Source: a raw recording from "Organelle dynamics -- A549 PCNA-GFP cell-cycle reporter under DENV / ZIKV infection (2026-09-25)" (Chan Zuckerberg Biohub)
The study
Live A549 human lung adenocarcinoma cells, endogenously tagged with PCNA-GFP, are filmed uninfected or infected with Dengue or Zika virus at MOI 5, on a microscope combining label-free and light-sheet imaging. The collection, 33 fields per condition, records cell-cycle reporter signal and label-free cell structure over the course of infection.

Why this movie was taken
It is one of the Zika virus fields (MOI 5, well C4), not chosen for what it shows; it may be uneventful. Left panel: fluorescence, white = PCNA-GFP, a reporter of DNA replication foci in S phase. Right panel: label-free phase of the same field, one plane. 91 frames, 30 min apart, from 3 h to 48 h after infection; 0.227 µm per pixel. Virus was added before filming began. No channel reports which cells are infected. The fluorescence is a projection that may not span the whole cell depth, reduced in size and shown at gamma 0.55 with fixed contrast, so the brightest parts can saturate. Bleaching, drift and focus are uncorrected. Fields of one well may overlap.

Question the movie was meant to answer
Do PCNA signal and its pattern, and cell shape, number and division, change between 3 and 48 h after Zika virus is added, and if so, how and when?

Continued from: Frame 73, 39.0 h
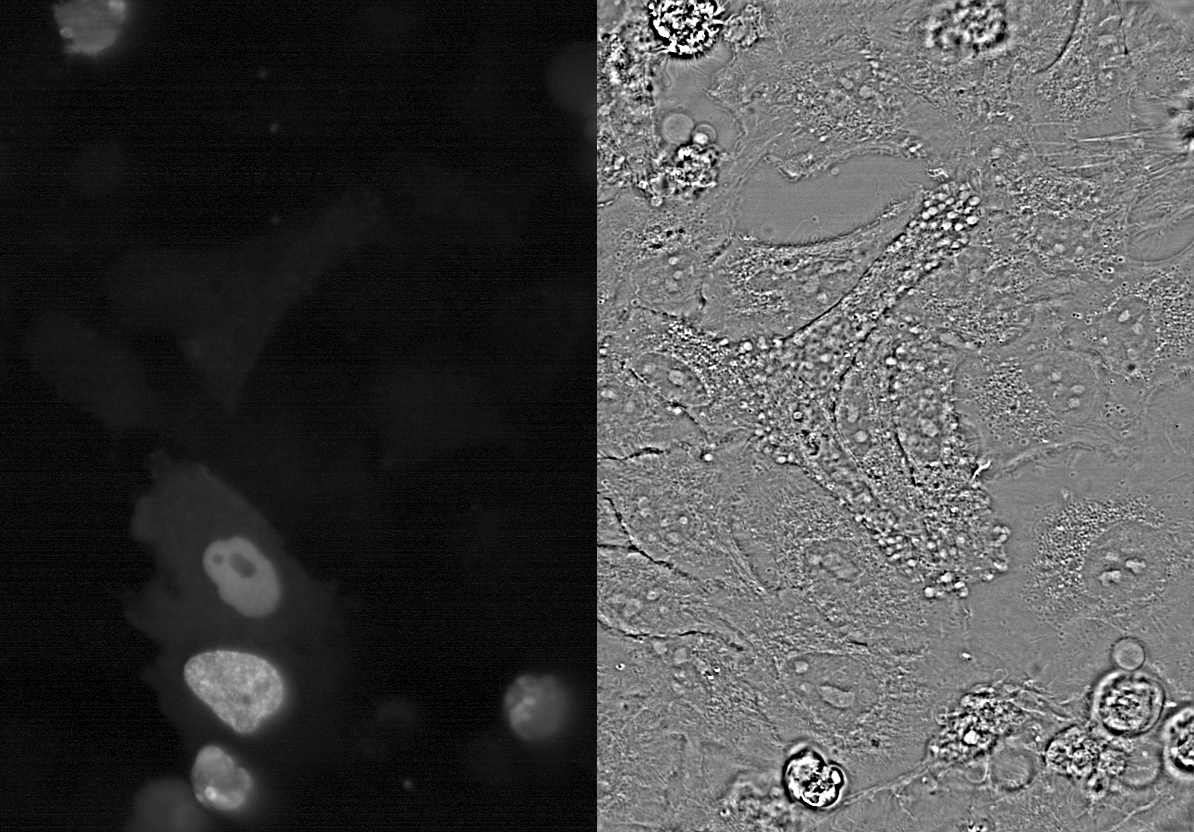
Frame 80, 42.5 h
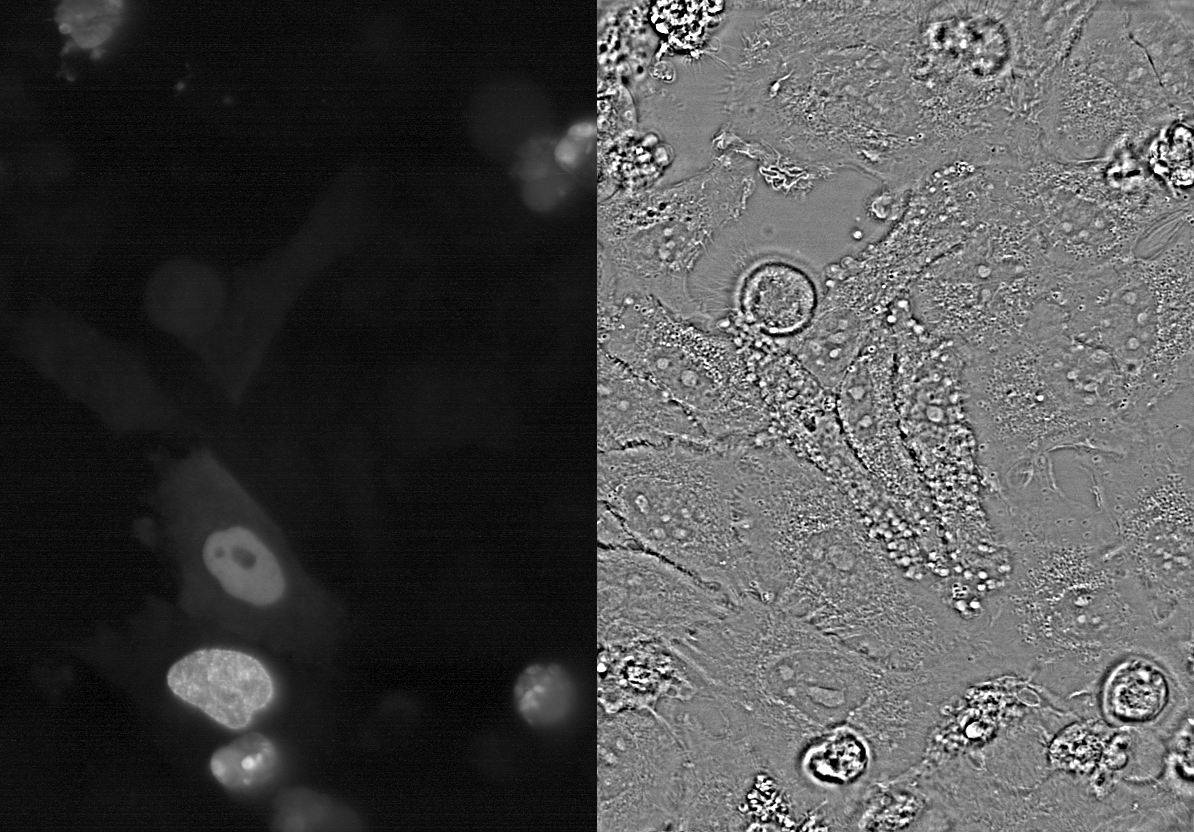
Division and death now run side by side. A flat, vesicle-rich cell at the right draws in at 40.5 h, becomes two contracted bodies anchored by spiky retraction fibres at 41.0 h and is spreading again by 41.5 h, almost certainly as daughters. Below the upper gap, another cell draws back its edge at 42.0 h and is a smooth sphere filled with faint PCNA-GFP at 42.5 h. Its radiating fibres and lack of blebs favour mitotic rounding. Mitotic entry therefore remains possible 42 h after Zika was added, though these cells may be uninfected.

An unlabelled cell near the lower left collapses into blebs by 39.5 h and stays so. A blebbed, PCNA-filled mass appears at the upper right then too, probably the smooth-nucleus cell that had detached, supporting its death. Another blebbed body shows at the lower edge by 41.5 h.

The replicating nucleus has carried foci for 12.5 h. PCNA now also lines its periphery, where later-replicating heterochromatin often lies. In uninfected cells here this rim appears in mid S phase, several hours before its end, and S phase lasts about 13.5 to 15 h, so the duration is not yet abnormal. The nucleus above stays smooth.

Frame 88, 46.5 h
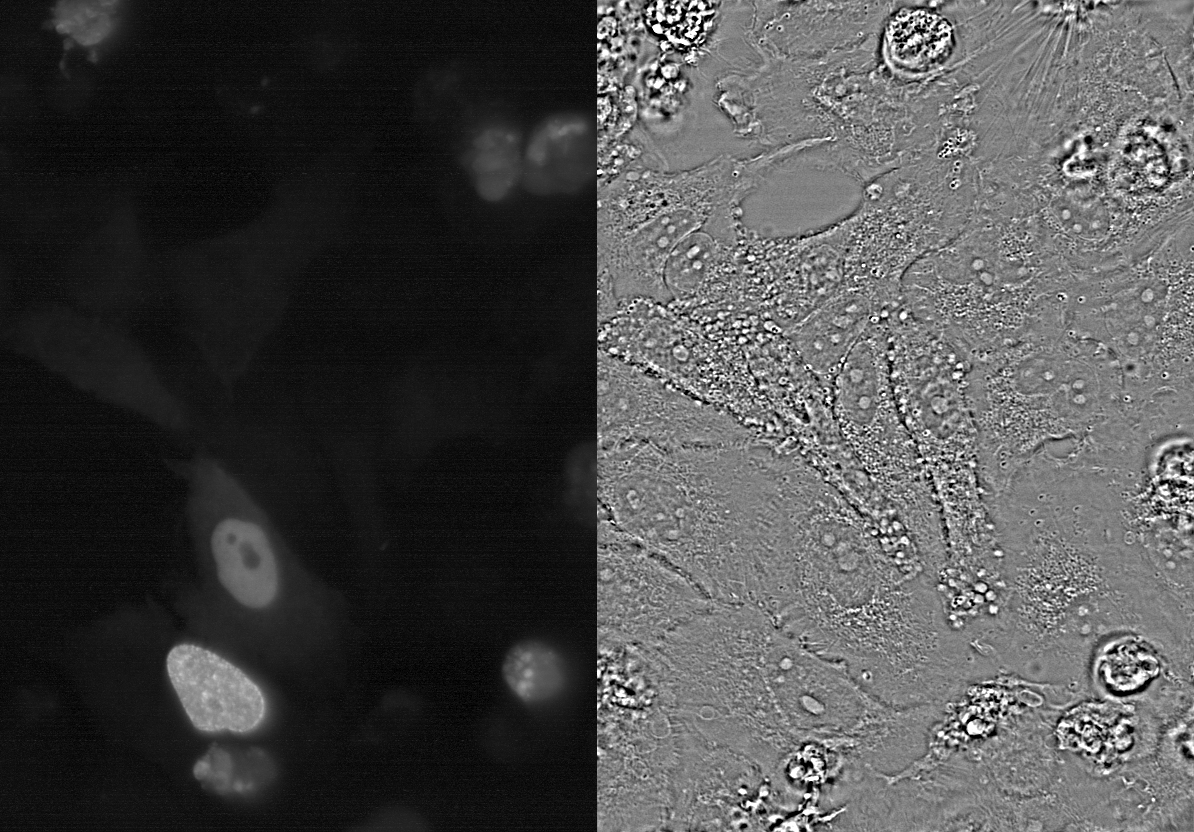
Division completes below the upper gap. The rounded cell I called mitotic has become two touching bodies by 43.0 h, and both are flat by 44.0 h, confirming that reading. Mitotic exit therefore still runs at normal speed about 43 h after Zika was added. As neighbours spread, the gap shrinks to a smooth-edged oval of about 240 µm², possibly shaped by tension along their margins.

The replicating nucleus has carried foci for 16.5 h, now longer than the 13.5 to 15 h of complete S phases in uninfected cells. PCNA forms a continuous peripheral line with fine internal foci, and its total has tripled, as in a normal S phase, but the coarse bright clusters that close S phase have not formed. Progress past mid S phase therefore looks slow. Its neighbour's nucleus stays smooth.

The lobed-nucleus cell's corpse loses its brightest PCNA patches between 43.0 and 44.5 h and breaks into dim fragments, probably through membrane failure, though focus may contribute. A blebbed mass with faint PCNA enters at the right edge. At the top, a cell blebs violently at 43.5 h, is angular and contracted at 44.5 h and becomes a granular sphere by 46.5 h; the early blebbing marks this as death rather than mitosis. The droplet-rich cells narrow and elongate without dying.

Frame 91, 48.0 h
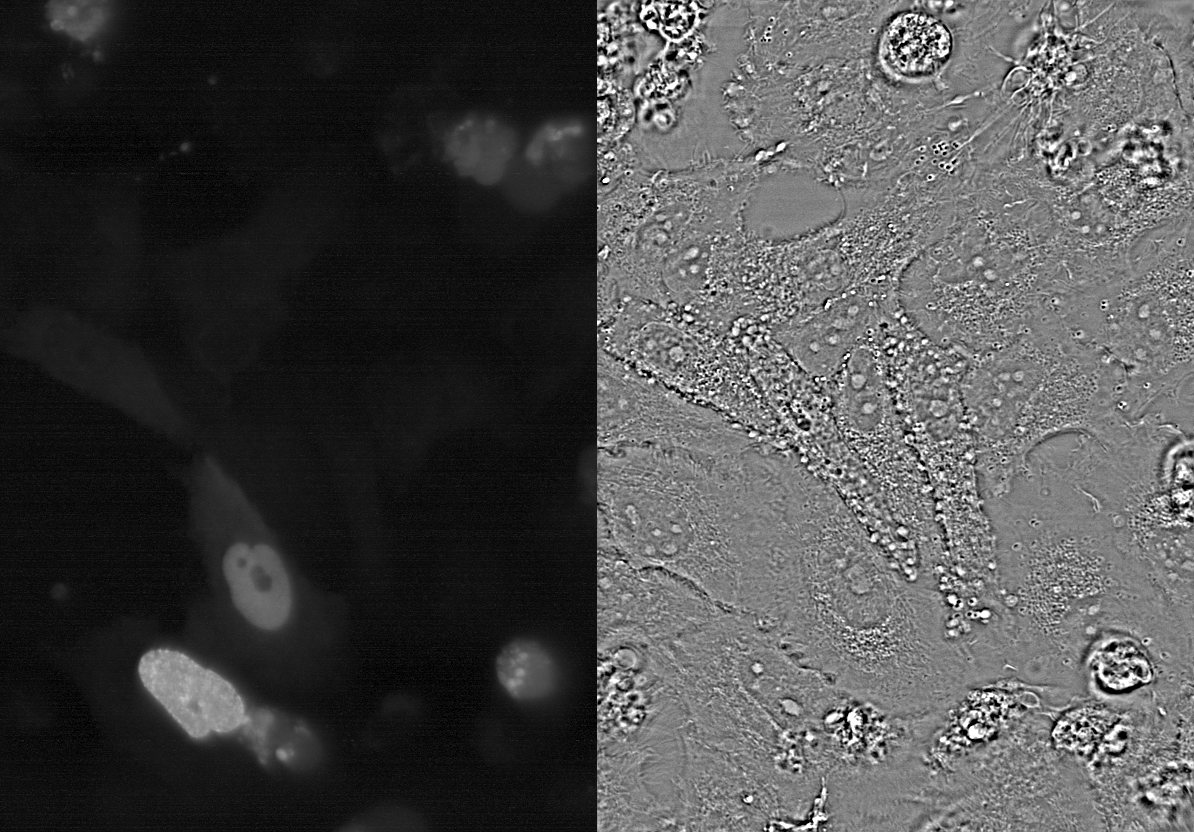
Survival and death still coexist at 48 h. The replicating nucleus has now carried PCNA foci for about 18 h, at least 3 h longer than complete S phases in uninfected cells. PCNA still lines its periphery over a fine internal pattern that fades slightly by 48.0 h, and its total has levelled off since about 45 h, but neither late S-phase clusters nor a smooth G2 nucleus has appeared. Replication is slow or stalling, though blur could hide late clusters. The nucleus lengthens as the corpse beneath it shifts aside and loosens. The neighbouring nucleus keeps smooth, weak PCNA, as in G1, but gains a cleft at one pole by 48.0 h. An indentation by cytoskeleton or a perinuclear viral factory is possible, but so is ordinary nuclear deformation.

At the upper right, where taut fibres showed at 46.5 h, a blebbed body moves into view by 47.0 h and stays, probably another dying cell. The granular sphere at the top remains undivided, as expected of a dead cell. Fibres radiate from a cell at the lower left edge at 47.0 h and are gone by 48.0 h, possibly from mitotic rounding.

Neighbours keep closing the oval gap, and the droplet-rich cells stay attached. Over the movie, mitosis persists while death clusters after about 30 h. Uninfected fields show no such death, so this fits Zika, though no marker identifies infected cells.

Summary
A549 cells crawl, spread, round up and divide, while PCNA-GFP reports DNA replication and nuclear integrity in the labelled minority. From 3 to 24 h the epithelium looks healthy: cells go from rounding to daughters in about an hour, and a labelled division at 15.5-19 h shows PCNA leaving and re-entering nuclei. One pair of daughters, already leaving mitosis at 3 h, takes until about 8.5 h to concentrate PCNA. Labelled nuclei stay smooth and weak, as in G1. The upper gap shrinks from about 4,300 to 160 µm² over the movie, and the lower gap has almost closed by 29 h.

From about 27 h several cells thicken around their nuclei. Blebbing begins by 29.5 h, collapses cluster from 31 to 39.5 h, probably apoptosis, and new ones continue to 47 h. Some corpses then balloon, suggesting secondary necrosis. At 30 h one nucleus gathers PCNA into foci and keeps them to 48 h, enlarging and tripling its PCNA. Its upper neighbour's PCNA stays smooth. Divisions at 41-44 h show that other cells still pass through mitosis.

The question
The movie answers this partly. PCNA changes in one way through replication (foci at 36.5 and 48.0 h, absent at 25.5 h) and in another through death, when it spreads or fragments. Cell shape changes most after about 27 h; compare 25.5 with 36.5 h. Division continues before and after death begins, so there is no field-wide mitotic block, but no rate was counted. Attached cells fill the gaps while dead cells accumulate, so net number is unclear. Two uninfected fields filmed the same way show no comparable death, and their labelled cells cycle repeatedly through S phase; a second field of this Zika well also fills with corpses. This favours a viral cause over phototoxicity, but it is one well per condition and no marker shows which cells are infected. In other work Zika-infected A549 cells lacking RIG-I shrink and bleb in apoptosis, while wild-type cells at low dose largely survive [PMC7349056].

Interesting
1. One S phase is slow, and its neighbour does not enter S phase. Foci last at least 18 h, against 13.5 to 15 h in three complete uninfected S phases, and the coarse clusters that end S phase there never form. Granularity peaking at the end of S phase is also known elsewhere [PMC5464964]. Replication stress is possible. The neighbour's low PCNA suggests G1 arrest or quiescence, but an uninfected daughter also stayed smooth for over 17 h. The durations are fairly secure, the causes not. Tests: EdU pulses, γH2AX and viral envelope staining.

2. Perinuclear thickening may foretell death. Four cells thicken at 27-28 h: the edge daughter, the cell left of the upper gap, the lower sister from the early division, and the smooth-nucleus cell at the upper right. All collapse, round up terminally or detach about 4 to 12 h later. A perinuclear ER compartment, as flaviviruses build [PMC10754076], could cause the thickening; early contraction is the alternative. Confidence in the sequence is moderate, in the cause low. Tests: ER and double-stranded RNA markers with a caspase reporter. The two sisters, followed throughout, die about two hours apart, so shared lineage or shared infection could set the timing.

3. Droplet-rich cells divide, keep their droplets and survive. Two of them round together at 10 h, and their progeny are still attached at 48 h. Their stores could be protective or incidental; they predate plausible viral effects. Confidence in protection is low. Tests: lipid-droplet and lamellar-body dyes, viral RNA, and blocking lipid storage.

